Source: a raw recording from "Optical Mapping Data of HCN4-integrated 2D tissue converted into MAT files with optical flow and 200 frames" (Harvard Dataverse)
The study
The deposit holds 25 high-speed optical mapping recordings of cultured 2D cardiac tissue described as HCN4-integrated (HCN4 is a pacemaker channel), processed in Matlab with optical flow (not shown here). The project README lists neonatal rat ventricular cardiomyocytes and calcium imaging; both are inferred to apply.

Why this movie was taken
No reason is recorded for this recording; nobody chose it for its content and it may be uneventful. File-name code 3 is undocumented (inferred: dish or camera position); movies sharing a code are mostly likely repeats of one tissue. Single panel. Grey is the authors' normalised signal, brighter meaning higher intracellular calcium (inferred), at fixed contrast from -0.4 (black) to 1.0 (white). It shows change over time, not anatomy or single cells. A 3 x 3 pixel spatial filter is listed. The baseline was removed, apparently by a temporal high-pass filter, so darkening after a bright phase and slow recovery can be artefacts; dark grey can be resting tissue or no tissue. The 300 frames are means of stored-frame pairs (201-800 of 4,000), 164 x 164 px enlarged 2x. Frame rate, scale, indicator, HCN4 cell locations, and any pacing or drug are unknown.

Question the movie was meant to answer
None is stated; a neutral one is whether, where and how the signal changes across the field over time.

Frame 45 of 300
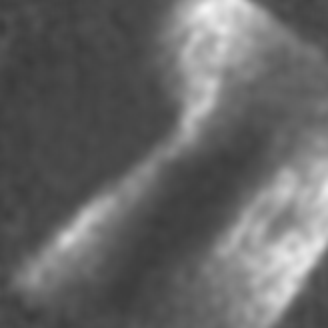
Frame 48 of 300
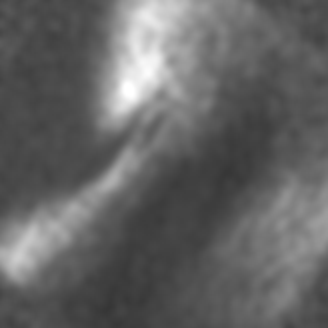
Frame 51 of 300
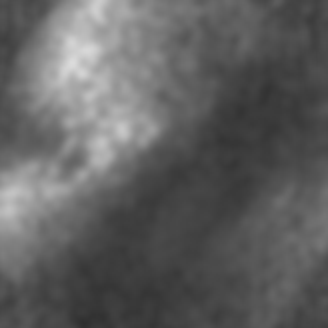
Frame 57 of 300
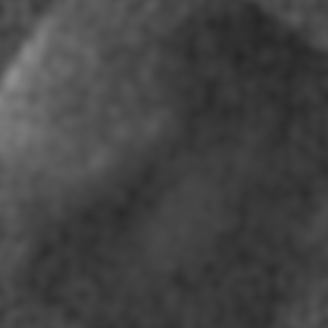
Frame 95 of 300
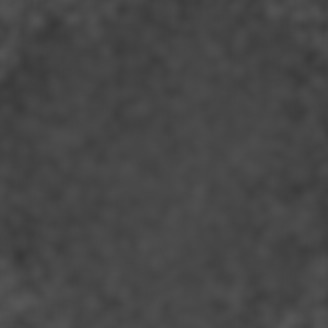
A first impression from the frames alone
Sideways spread is several times faster in the upper sheet than beside the focus, in the same sheet and beat. Seen: the left flank creeps sideways by only a few percent of the inner half-field per frame (about frames 39-48). The lobe's left face crosses about a sixteenth of the field per frame in roughly the same direction (48-51, 118-122, 188-193, 257-261), several times faster on rough contact-sheet estimates. Along the long axis the front is only modestly faster than this lobe face. One alignment direction with one anisotropy ratio cannot explain both. Inference: (a) a faster rim of cells along or just outside the top of the field feeds successive aligned strands in turn, so the sideways speed is a phase effect; (b) sideways coupling or excitability is truly higher there; (c) the cells near the focus are poorly excitable. The notes mention options like these, but the summary does not list the contrast as an open result.

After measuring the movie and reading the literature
Heart-cell wave starts slow, speeds up outward
In four recordings, probably of one sheet of cultured heart cells, all 15 measured beats crept out of a dim starting zone and moved several times faster by the time they neared the bright upper edge, so one fixed pair of along-strand and across-strand speeds cannot describe the sheet; why it is slower near the start is untested.

What cannot be tested comes first: there is no second pacing site, no image of strand direction, cell density or HCN4 location, and the four recordings are probably one tissue. The cause of what follows is untested.

The wave starts as a narrow ring in a dim patch, stretches along an axis near 51 degrees, and later sweeps left across the upper sheet as a broad lobe. The lobe's face is faster than the ring's left flank in 15 of 15 beats, by 3.0-4.4 times over five timing methods. In this movie the flank moves at about 2.7 px/frame and the lobe at 9.0.

The reader's inference needs correcting. The flank heads at about 140 degrees, across the strands; the lobe heads at about 170, only some 60 degrees off the strand axis. One tensor, 18 px/frame along and 2.3 across, gives both, and activation in the lobe runs down the strands at an apparent 18-25 px/frame. So this pair does not show higher sideways coupling in the lobe. That along-strand speed, however, is seen only far from the focus.

A regional difference is seen better elsewhere. At far upper right the front has nearly the flank's heading but moves at 8.4-8.8 px/frame, where the tensor predicts 2.4-3.5. Transverse-moving fronts speed up through every amplitude bin, and the upper-right tip accelerates, in 15 of 15 beats. The lower-left tip accelerates in 12 of 15; all three 1220 beats fail, near a patch too dim to time.

Pair averaging, 3 x 3 filtering and high-pass filtering did not create the gradient in synthetic uniform sheets, and blur changed the flank speed by up to about 18%. The 600-frame excerpt limits the number of beats, not the contrast within each.

Several models compete. Speed following amplitude, speed following distance, and a uniform sheet with a fast rim fit about equally (rms 1.72, 1.79, 1.78 frames); amplitude plus rim fits best with more parameters. The rim model matches the lobe almost exactly but misses the upper-right front and the axial acceleration. Amplitude and distance each keep an independent correlation.

The preferred reading, inferred, is an aligned patch that conducts poorly and opens into a better-coupled or more excitable sheet. Low amplitude and slow rise at the focus and weaker texture above fit; undocumented normalisation weakens this, and strand rotation at upper right is open.

Varying conduction within such monolayers is known (PMC4452796). Only this arrangement around a spontaneous focus was not found in print.

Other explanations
Fast rim feeding uniform strands in turn (reader's a): uniform tensor (16.6/2.8) with a rim at 9 px/frame predicts lobe 9.3 at 170 deg, almost exactly as seen. It gives 5.2 at upper right (8.4-8.8 seen), and a uniform interior cannot give the axial acceleration: a synthetic uniform sheet gives a flat or slightly falling tip speed. Its rms is nearly that of the amplitude model. About 0.2 as sole cause, 0.5 as contributor to the lobe. Untested: the rim lies outside or at the edge of the field.

Higher sideways coupling in the lobe itself (reader's b): not required by the velocities there and not excluded. About 0.2. It, or strand rotation, is needed at far upper right; the masked texture there points to 29 deg at low coherence 0.20, so rotation is open.

Poorly excitable cells near the focus (reader's c): part of the best explanation; not separable from weak coupling or low density.

Curvature slowing near a source: the flank is nearly straight yet slow; about 0.05 as main cause, not modelled.

Processing artefact: <0.03 as main cause. Pair averaging, 3 x 3 filtering and a simulated high-pass on a uniform sheet with the observed amplitude map return flat speeds across the amplitude bins (2.3-2.4 imposed 2.3; 6.1-6.2 imposed 6); added blur changes the flank by up to about 18%.

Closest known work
Nearest: PMC4452796 (opened in passages), neonatal rat monolayer calcium mapping with local conduction delay varying along a re-entrant path (0.15 versus 0.4 s/cm), attributed to non-uniform connexin or curvature. Same: within-sheet speed heterogeneity in calcium maps. Different: re-entry, no strand-aligned focus. Left as new: only this particular arrangement, a spontaneous focus in a dim aligned patch with speed rising outward along and across the axis.

PMC5554264 (opened): neonatal rat monolayers on aligned nanofibres, velocity ratio 1.4-2.6 in L-shaped samples. The apparent 7-8 here mixes vL and vT from different regions.

PMC6506689 (opened): ellipse fits lose accuracy away from the pacing site because fibre fields vary; two or three pacing sites are needed. Same inference limit; atrial method paper.

PMC4244803 (opened): review of weak coupling and gradients around the sinoatrial node. Same logic; intact node.

PMC5877903 (opened): simulated pacemaker-containing anisotropic monolayers (vL 24.3, vT 10.4 cm/s); no speed gradient in the passages read.

PMC6062105 (abstract only): micro-obstacles slow macroscopic conduction.

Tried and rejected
Edge-contaminated texture direction at upper right (152 deg) replaced by a masked estimate. Uniform tensor over the whole sheet rejected (implausible vL 47-68, rms 2.3). Dim patch plus blur, and pair averaging plus spatial and high-pass filtering, rejected as causes by simulation. Amplitude alone as predictor rejected: distance keeps a partial correlation of 0.52-0.64. Cycle length rejected as the driver: intervals of 63-84 frames leave the contrast. Absolute lobe speed does differ between recordings (9.0 in 1216, 9.9-10.7 elsewhere). A per-pixel tensor from different wave directions could not be fitted, since headings differ by about 10 deg or less between recordings in the regions used.

